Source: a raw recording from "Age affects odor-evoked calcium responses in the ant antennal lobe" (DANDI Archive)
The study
The authors image odour-evoked calcium signals in the antennal lobe of living clonal raider ants (Ooceraea biroi) and ask whether odour coding differs between young, nurse-like ants (about two weeks old) and older, forager-like ants (about two months old). Ants receive general odorants, alarm pheromones or paraffin oil solvent.

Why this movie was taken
It is one of many trials collected across ants, ages, odours and two concentrations (3% and 48%). This is an 18-day-old clonal line B worker given 48% isopropanol, a general odorant, triggered from 2.4 to 7.4 s. GCaMP6s in Orco-positive olfactory sensory neurons reports calcium in their axons in the glomeruli. Right antennal lobe; up is lateral, right anterior. Top row: mean of 4 planes 25-70 µm deep; bottom row: mean of 4 planes 85-130 µm deep. Left: fluorescence; right: dF/F against the first 3 volumes (dark grey none, brighter a rise, black a fall). 40 two-photon volumes, 1.21 s apart, 0 to 47.18 s; 0.385 µm per pixel. Only 8 of 33 planes are used, so some glomeruli are missed. Planes are aligned in x and y only: depth shifts can mimic rises or falls, and bleaching is uncorrected.

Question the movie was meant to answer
Does calcium in the glomeruli change with isopropanol in this young ant, and if so where, when and for how long?

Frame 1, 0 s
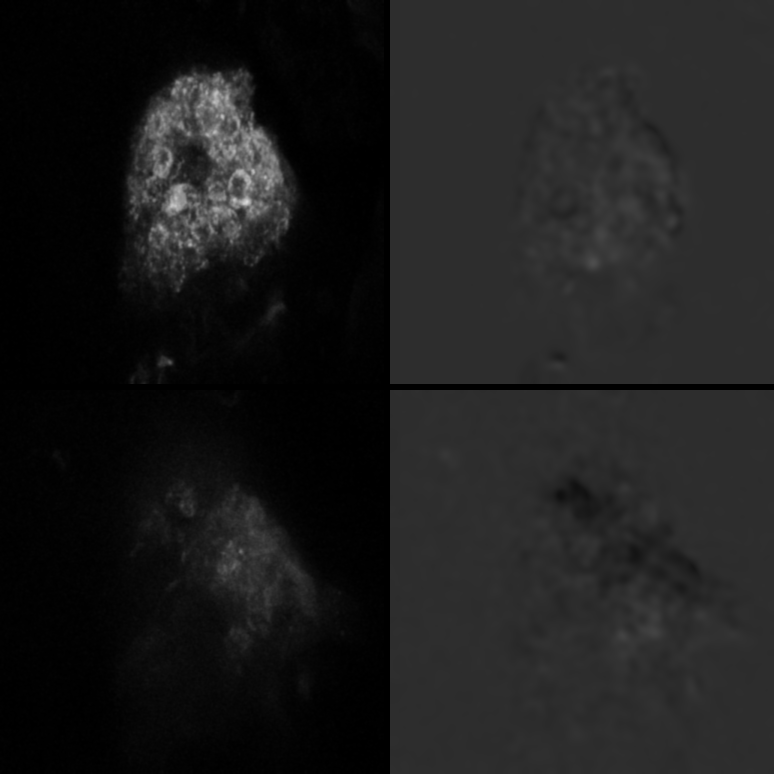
The Orco-positive olfactory sensory neurons send axons from the antenna into the antennal lobe, where they end in glomeruli, the small compartments in which they contact projection neurons and local interneurons. In insects generally, neurons sharing an odorant receptor converge on the same glomerulus, and ants have several hundred. When an odorant opens receptor-Orco channels, the neurons fire, calcium enters their terminals and GCaMP6s brightens. A glomerulus's signal therefore reports sensory input, not the lobe's output. Isopropanol at 48% will test which receptor channels this young worker recruits, and for how long.

The odour is not due until 2.4 s, so the lobe is at rest. Resting GCaMP6s fluorescence outlines packed glomeruli in the shallow lobe, several as rings, probably because labelled terminals crowd the rim around a core with fewer of them. The unlabelled patch among them probably holds tracts or other processes without the sensor. The deeper lobe is dimmer, perhaps from light scattering as well as sparser axons.

No glomerulus stands out as active. The deep lobe has patches of decrease beside a faint increase, and this volume is itself part of the baseline, so a small depth shift or ongoing resting fluctuation is likelier than odour-driven inhibition.

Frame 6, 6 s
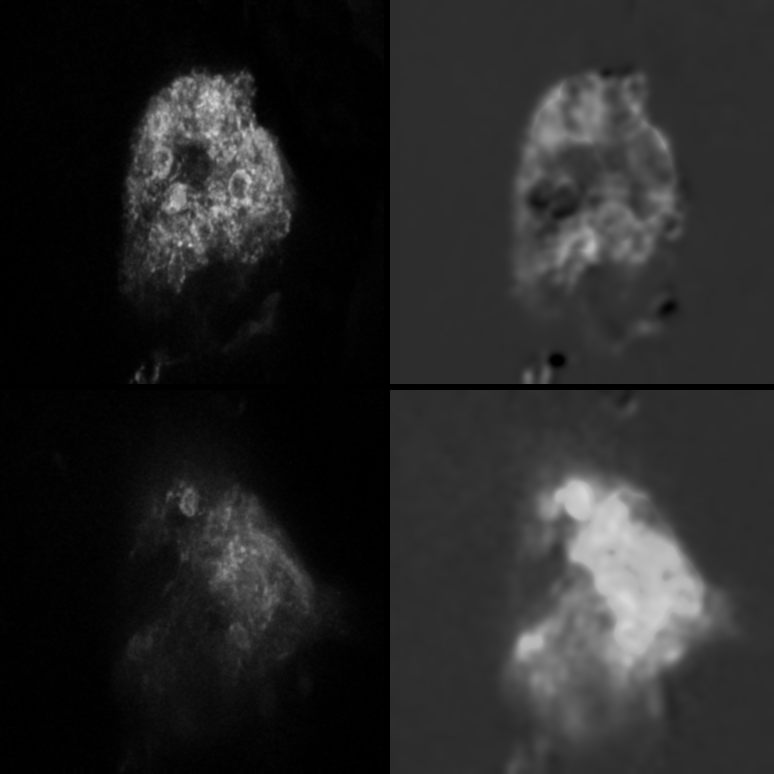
The odour reaches the antenna and sensory input arrives in the deep lobe, one glomerulus first. About a second after the trigger, a compact glomerulus at its lateral edge stands about 36% above baseline while the rest of the deep lobe has barely changed, and it has doubled by 4.8 s. Odour delivery and slow GCaMP6s kinetics probably account for the short lag. The site was already creeping up by about 10% per volume during the baseline, so the exact onset is uncertain, but the later steps are much larger. Its early, confined rise is good evidence of receptor neurons that isopropanol excites strongly.

By 4.8 s calcium signal rises through much of the anterior deep lobe, and by 6 s it has nearly doubled there, with a second compact focus at the posteromedial edge. More receptor types may be recruited as odour builds up. Structures outside the lobe shift just as this begins, but the shallow glomeruli keep their resting pattern, so a depth shift is unlikely to explain most of it.

The shallow glomeruli rise more weakly and unevenly, by about a quarter overall. A small area beside the bright posterior glomerulus falls by roughly a fifth, through slight movement or reduced firing.

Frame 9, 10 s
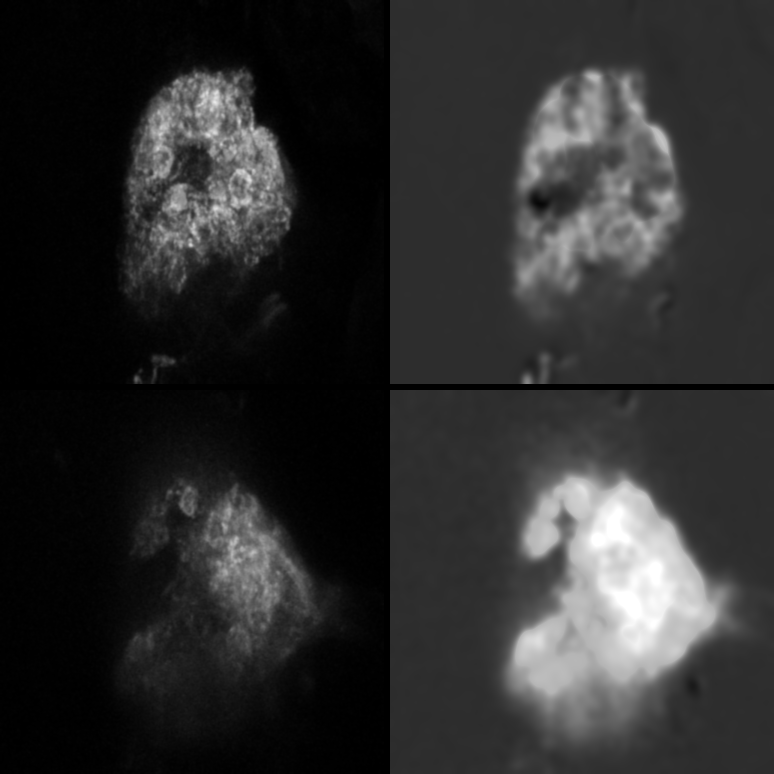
The deep lobe's calcium signal keeps climbing after the odour valve should have closed at 7.4 s, from about twice its baseline at 7 s to nearly three times by 10 s. The first-responding lateral glomerulus has levelled off at about 130% above baseline, while a neighbour just posterior to it brightens into a distinct compact body and the posteromedial focus widens into a patch joined to the anterior lobe. Lingering isopropanol and the slow decay of calcium and GCaMP6s could sustain a response past offset. The different time courses might reflect receptor neurons that respond or adapt at different rates, although the first glomerulus could also be near sensor saturation.

The shallow glomeruli rise steadily too, to about 40% above baseline. Tissue medial to the lobe shifts back and forth between volumes, but the shallow glomeruli keep the same rings, bright bodies and unlabelled patch they had at rest. The planes have therefore not moved far in depth, and a rise this large and smooth at both depths is best read as calcium in the sensory axons.

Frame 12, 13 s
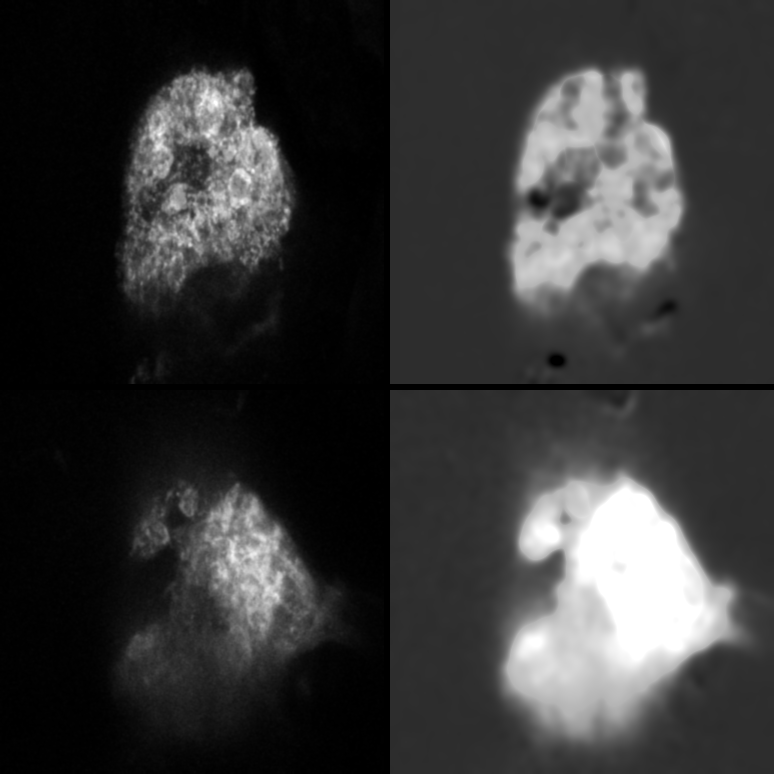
Calcium is still accumulating in the sensory axons at both depths some five seconds after the valve should have closed. The shallow glomeruli, already about 44% above baseline at 11 s, climb faster to about 76% by 13 s, most strongly along the medial margin, where newly raised glomeruli fill out the lobe's medial border in dF/F. The deep lobe rises in parallel, from about 235% to 350% above baseline. Lingering isopropanol could still be driving neurons, or strongly depolarised axons may be slow to recover.

The bright posterior glomerulus keeps its resting brightness while its surroundings rise, so it only looks darker by comparison; its neurons probably respond little. The main rings and the unlabelled patch are still recognisable, so depth movement is not needed to explain most of this gain, although faint labelled spots beginning to show in the patch at 13 s could be the first sign of the tissue drifting in depth.

The first-responding lateral glomerulus holds its level while its posterior neighbour keeps brightening into a ring-like body, which fits different response kinetics in the two receptor populations.

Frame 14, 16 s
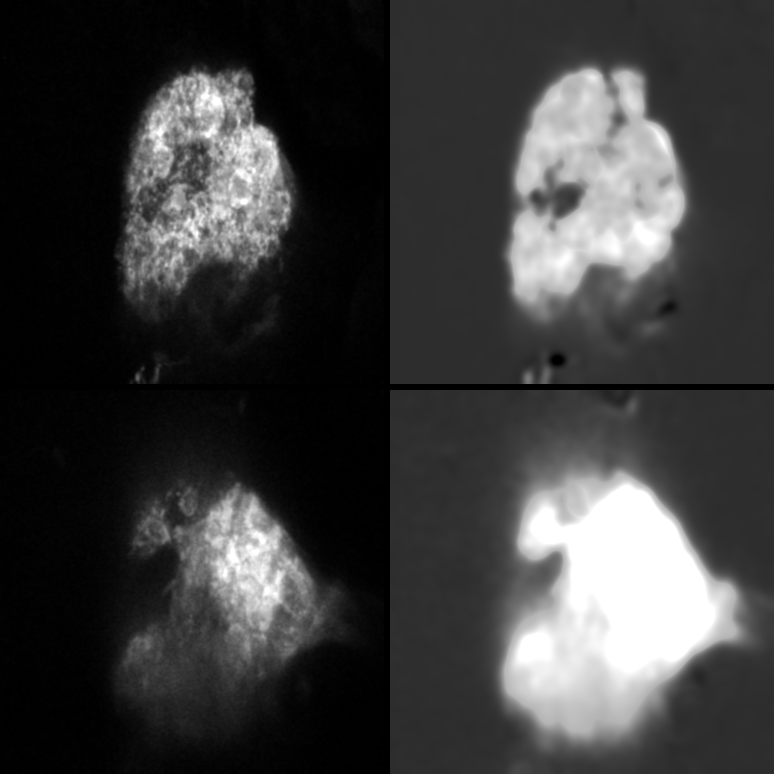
The calcium signal is still growing about eight seconds after the valve should have closed, and slow depth drift now joins it. Shallow GCaMP6s rises over two volumes to about 125% above baseline, strongest along the medial margin, and ring-shaped glomeruli lose contrast as their cores and surroundings brighten. Lingering isopropanol could sustain such a rise, but poorly selective, late growth might instead reflect a nonspecific depolarisation of the axons.

The unlabelled patch fills with labelled texture, going from about a quarter to half the brightness of its surroundings although it stayed dark through the earlier rise. New labelled tissue is therefore probably sliding into the planes, even though the lobe's outline stays nearly the same, and dF/F in and near the patch now mixes calcium with position. The small group of decreased glomeruli beside it shrinks but persists.

The deep lobe brightens further, to about five times its baseline increment at 6 s, spreading posteriorly and medially. The first responder begins to fall while its posterior neighbour stays elevated, so recovery or slippage may be starting at that one site; the rest of the lobe shows none.

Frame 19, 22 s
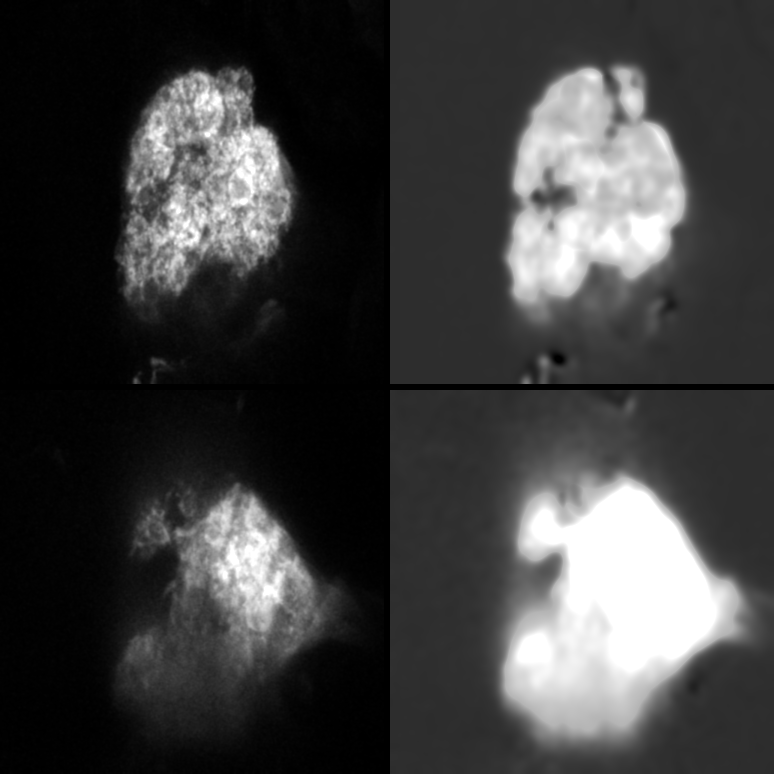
Calcium in the sensory axons reaches a plateau, about 12 s after the valve should have closed. The deep lobe levels off at five to six times above its baseline from about 18 s, and the shallow lobe peaks near 150% above baseline at about 19 s, with medial glomeruli gaining most. High-affinity GCaMP sensors of this family lose calcium in about a second or less in vitro (PMC5138832), so the sensor alone would not hold this signal; the axons are probably still loaded with calcium, through lingering isopropanol or slow recovery from a strong, nonspecific stimulus. In fly receptor axons, calcium can also outlast the odour (PMC5960692).

Depth drift continues through this interval. The unlabelled patch fills until it is about three-quarters as bright as its surroundings, and the bright posterior glomerulus gives way to a differently shaped structure. Fine shallow comparisons with baseline are therefore unsafe, although the larger, unselective deep plateau is still best explained by calcium.

The first-responding lateral glomerulus fades from about 18 s and loses half its dF/F, while its posterior neighbour stays high. Its neurons may be adapting or recovering first, but in drifting tissue the loss also fits that small glomerulus slipping out of the sampled planes.

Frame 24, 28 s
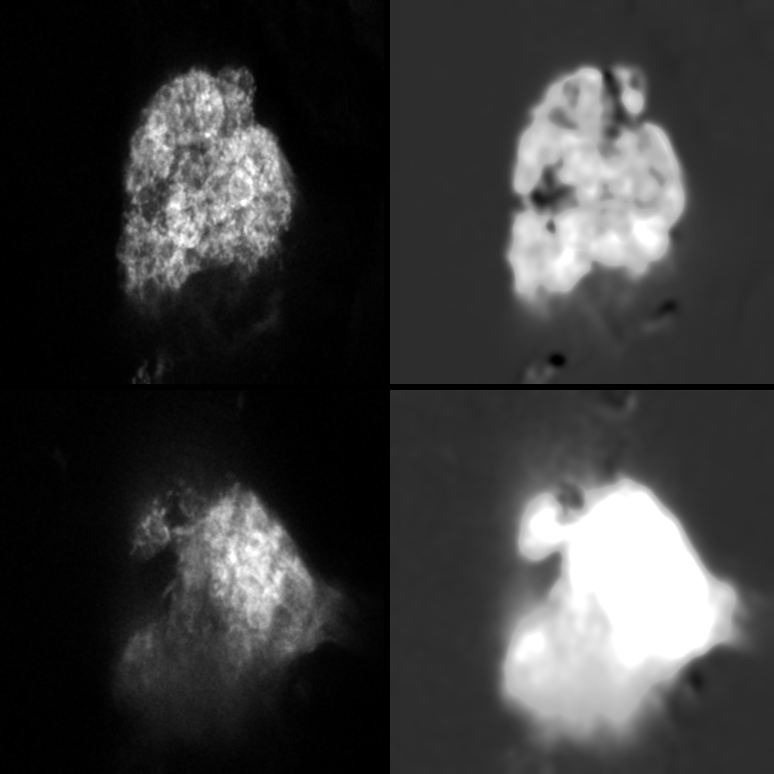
Both depths pass their peak together, and calcium in the sensory axons starts to fall about 17 s after the valve should have closed. From about 24 s shallow dF/F drops in patches: first in lateral glomeruli and around the former unlabelled area, then in central and anterior ones, with medial glomeruli staying highest. The deep lobe's GCaMP6s fluorescence falls in the same volumes, its dF/F going from about 560% to 470% above baseline, although the saturated display hides this. The simplest reading is that the axons are repolarising and clearing calcium as isopropanol washes away. Bleaching could add to the fall.

Fine texture sharpens as the signal recedes, but the resting rings do not return: the patch stays filled and the bright posterior glomerulus stays replaced. The tissue has therefore settled at a different depth rather than drifting back, which means signal near or below baseline cannot be read as calcium alone.

The posteromedial focus shrinks a little. The first-responding lateral glomerulus falls to roughly 20% above baseline, while its posterior neighbour stays high, so early recovery or slippage out of the planes both remain possible.

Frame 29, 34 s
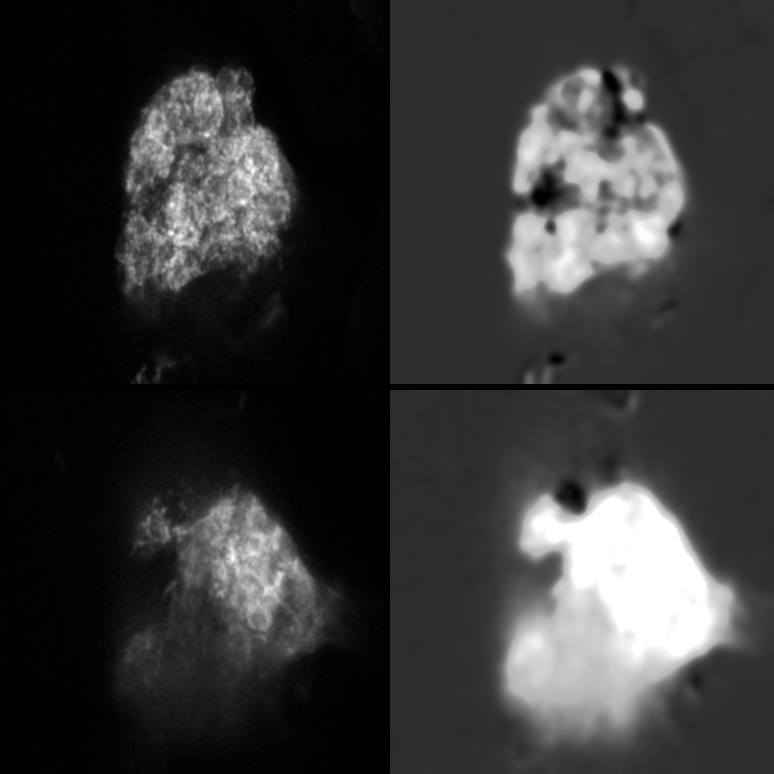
Recovery continues at both depths about 25 s after the valve should have closed. The deep lobe drops from about 450% to 350% above baseline, enough for the saturated anterior dF/F to break into uneven patches by 34 s while ring outlines sharpen, and the posteromedial focus fades too. Calcium is probably being cleared as input weakens, faster in some glomeruli than others, but most of the deep lobe is still well above rest.

The shallow decline continues gradually, from about 105% to 80% above baseline, with lateral, central and anterior glomeruli losing signal while medial ones hold on longest. Drift contributes: the bright anterior ring loses its outline instead of sharpening, and a decrease appears at the anteromedial border.

The first-responding lateral glomerulus sinks to nearly 20% below baseline and its ring is almost lost, which suits slippage from the planes. Yet in another isopropanol trial on this ant, the same glomerulus also rises early and then sinks below baseline with its ring still in view and the shallow pattern held. Suppressed spontaneous firing after strong excitation, or bleaching, therefore remains a real alternative. Its posterior neighbour stays elevated, only slightly weaker.

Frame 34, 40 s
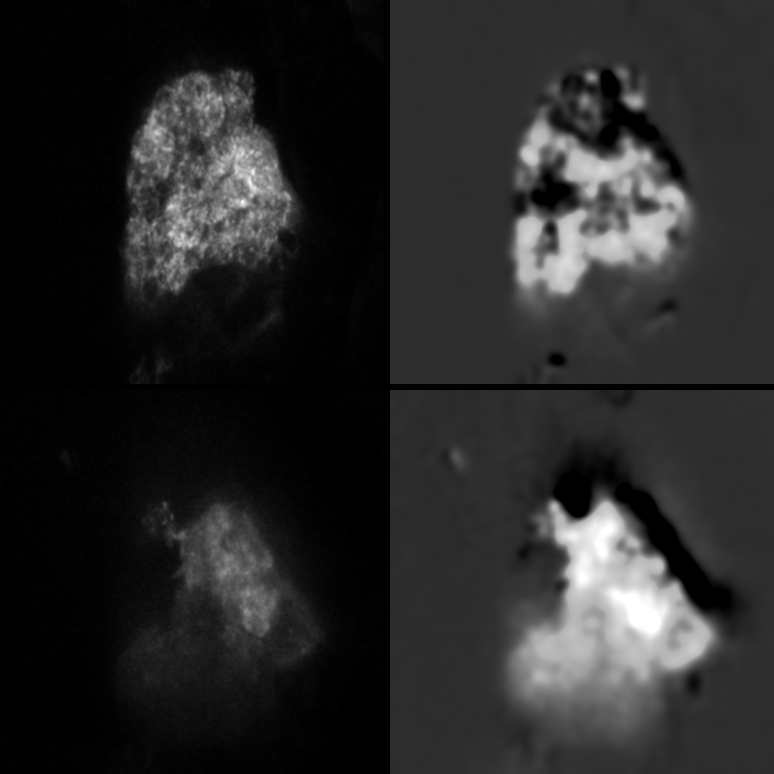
Calcium in the sensory axons keeps recovering until 39 s, then the brain apparently moves. Through 39 s the shallow lobe falls from about 75% to 60% above baseline, losing most laterally, and the deep anterior lobe's saturated dF/F recedes further as GCaMP6s fluorescence dims, as expected if calcium is still being cleared more than 30 s after the valve should have closed. Decreases at the anterior deep border last one volume each, at 35 and 37.5 s, so they are probably small movements.

At 40 s, within one volume, the anterolateral border falls below baseline at both depths, deep fluorescence drops by nearly half, and the glomerular pattern changes. Receptor neurons falling silent together would not darken one continuous edge or reshape the lobe; a shift, probably including depth, fits better. Muscle contraction in the head is one possible cause.

The first responder's neighbour drops sharply in this same step, so that is not evidence of recovery, and the first responder's sudden further fall is likewise mostly displacement. Deep central and shallow medial glomeruli still read above rest, but their size can no longer be compared with earlier volumes.

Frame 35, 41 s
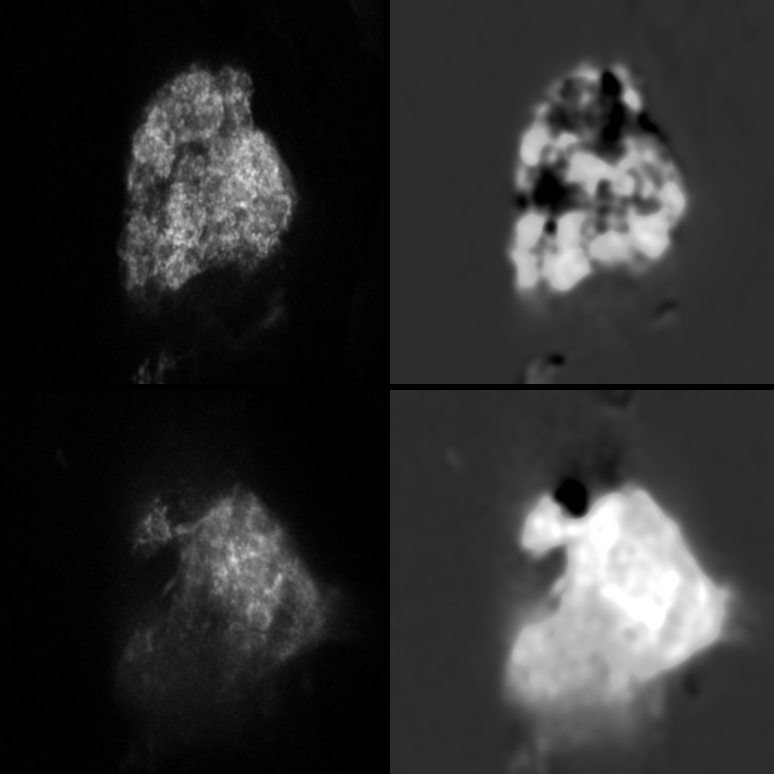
The brain returns to about where it was at 39 s, so the jump in deep dF/F is displaced tissue coming back rather than a second wave of sensory input. In one volume the deep anterolateral border goes from well below baseline to well above it, the lobe's section widens, and the glomerular pattern matches the one seen just before the jump. The planes probably cut deeper, dimmer tissue at 40 s and have now recovered their earlier level. A brief muscle twitch would fit this speed, while renewed odour drive would not restore a former outline.

With position restored, the volumes on either side of the jump can be compared: deep signal is about 210% above baseline against 250% at 39 s, and the shallow lobe about 47% against 58%. Calcium is therefore probably still being cleared.

The first responder's posterior neighbour brightens again as a compact body, supporting the view that its drop was movement. The first responder recovers only to its level just before the jump or slightly below, still under baseline, so its decline predates this movement and its cause is not settled.

In the shallow lobe the anterolateral decrease mostly lifts, and medial glomeruli remain above rest.

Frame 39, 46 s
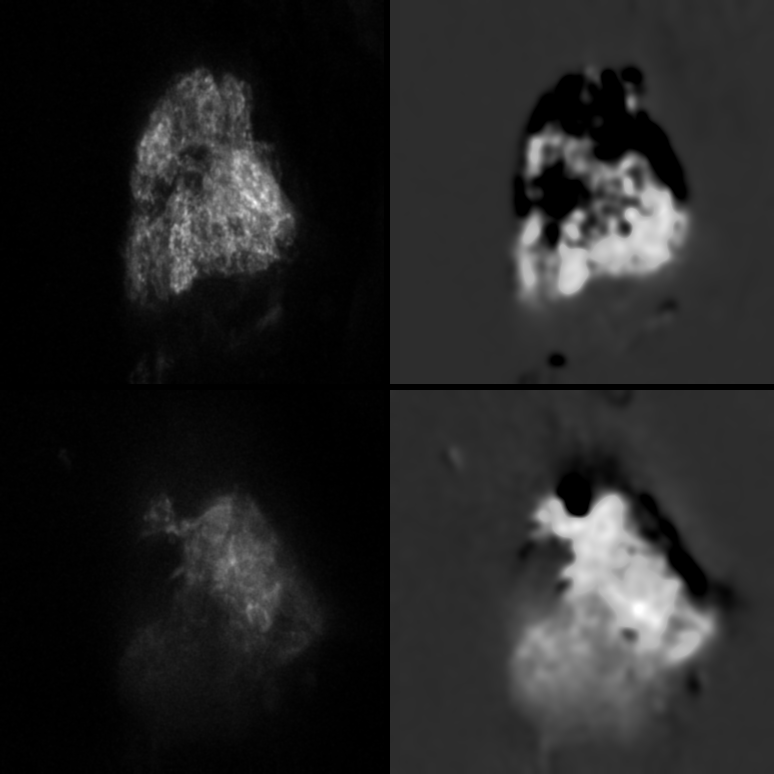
The brain moves again at 46 s, in the same direction as at 40 s but not to the same place. In one volume the anterolateral border falls below baseline at both depths, the deep section narrows and the shallow lateral glomeruli darken together, a continuous pattern that receptor identity would not predict. The shallow decrease is much larger than at 40 s, while the first responder's posterior neighbour is less fully lost. Recurrence makes intermittent head or gut muscle contraction more plausible, though nothing here identifies the muscle. Similar jumps occur in this ant's other isopropanol trial and in its alarm-pheromone trial, so they need no particular odour.

Between the two jumps the lobe held its outline from 41 to 45 s, apart from a partial shift at 44 s, so these volumes allow a fair comparison. Deep signal falls from about 210% to 165% above baseline, with posteromedial dF/F becoming weaker and patchier, and the shallow lobe falls from about 47% to 34%. The sensory axons are therefore probably still clearing calcium nearly 40 s after the valve should have closed. The first-responding glomerulus stays below baseline throughout, while its posterior neighbour stays high until the movement trims it. Recovery is incomplete.

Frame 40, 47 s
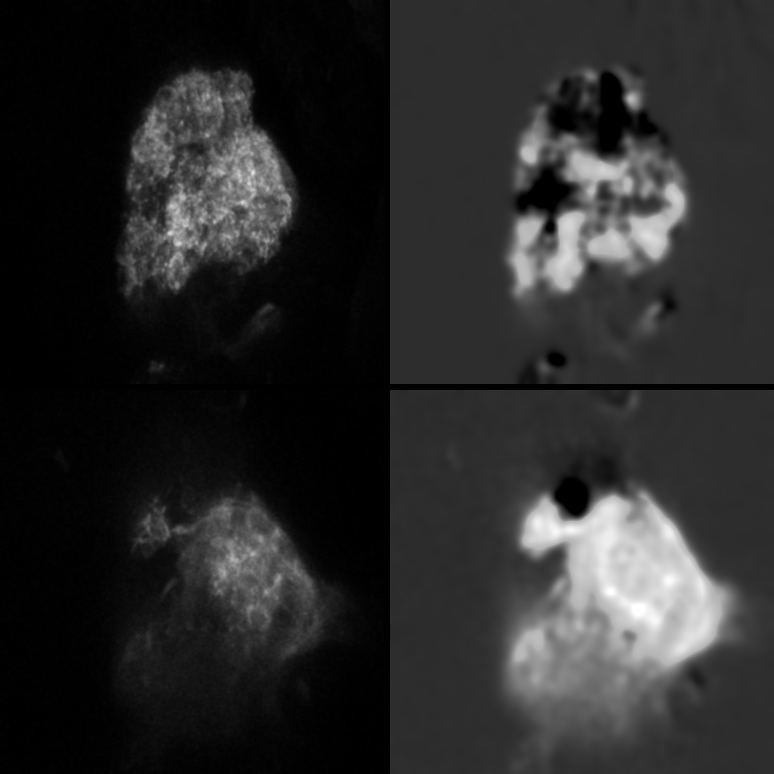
The brain swings back towards its 41-45 s position, so the last deep dF/F jump is again probably displaced tissue rather than fresh sensory input. In one volume the deep anterolateral border goes from below to above baseline, the lobe widens, and the first responder's posterior neighbour regains its ring outline and high signal. The shallow lateral decrease mostly lifts, while the anteromedial elevation breaks into patches, so position now strongly shapes dF/F. The first-responding glomerulus stays below baseline in both positions; suppressed firing and earlier slippage remain unresolved.

Overall, calcium very probably does rise after isopropanol: first in one deep lateral glomerulus about a second after the trigger, then from 4.8 s across the deep lobe and, more weakly, the shallow one, with medial shallow glomeruli gaining most later. Both depths decline from about 24 s, with incomplete recovery. The rise up to about 12 s is the firmest evidence, because the shallow glomeruli still held their resting pattern; after that, depth drift mixes with calcium. This ant's other isopropanol trial repeats the early lateral glomerulus and a smaller deep rise, but without a solvent trial the broad component cannot be assigned securely to odour receptors.

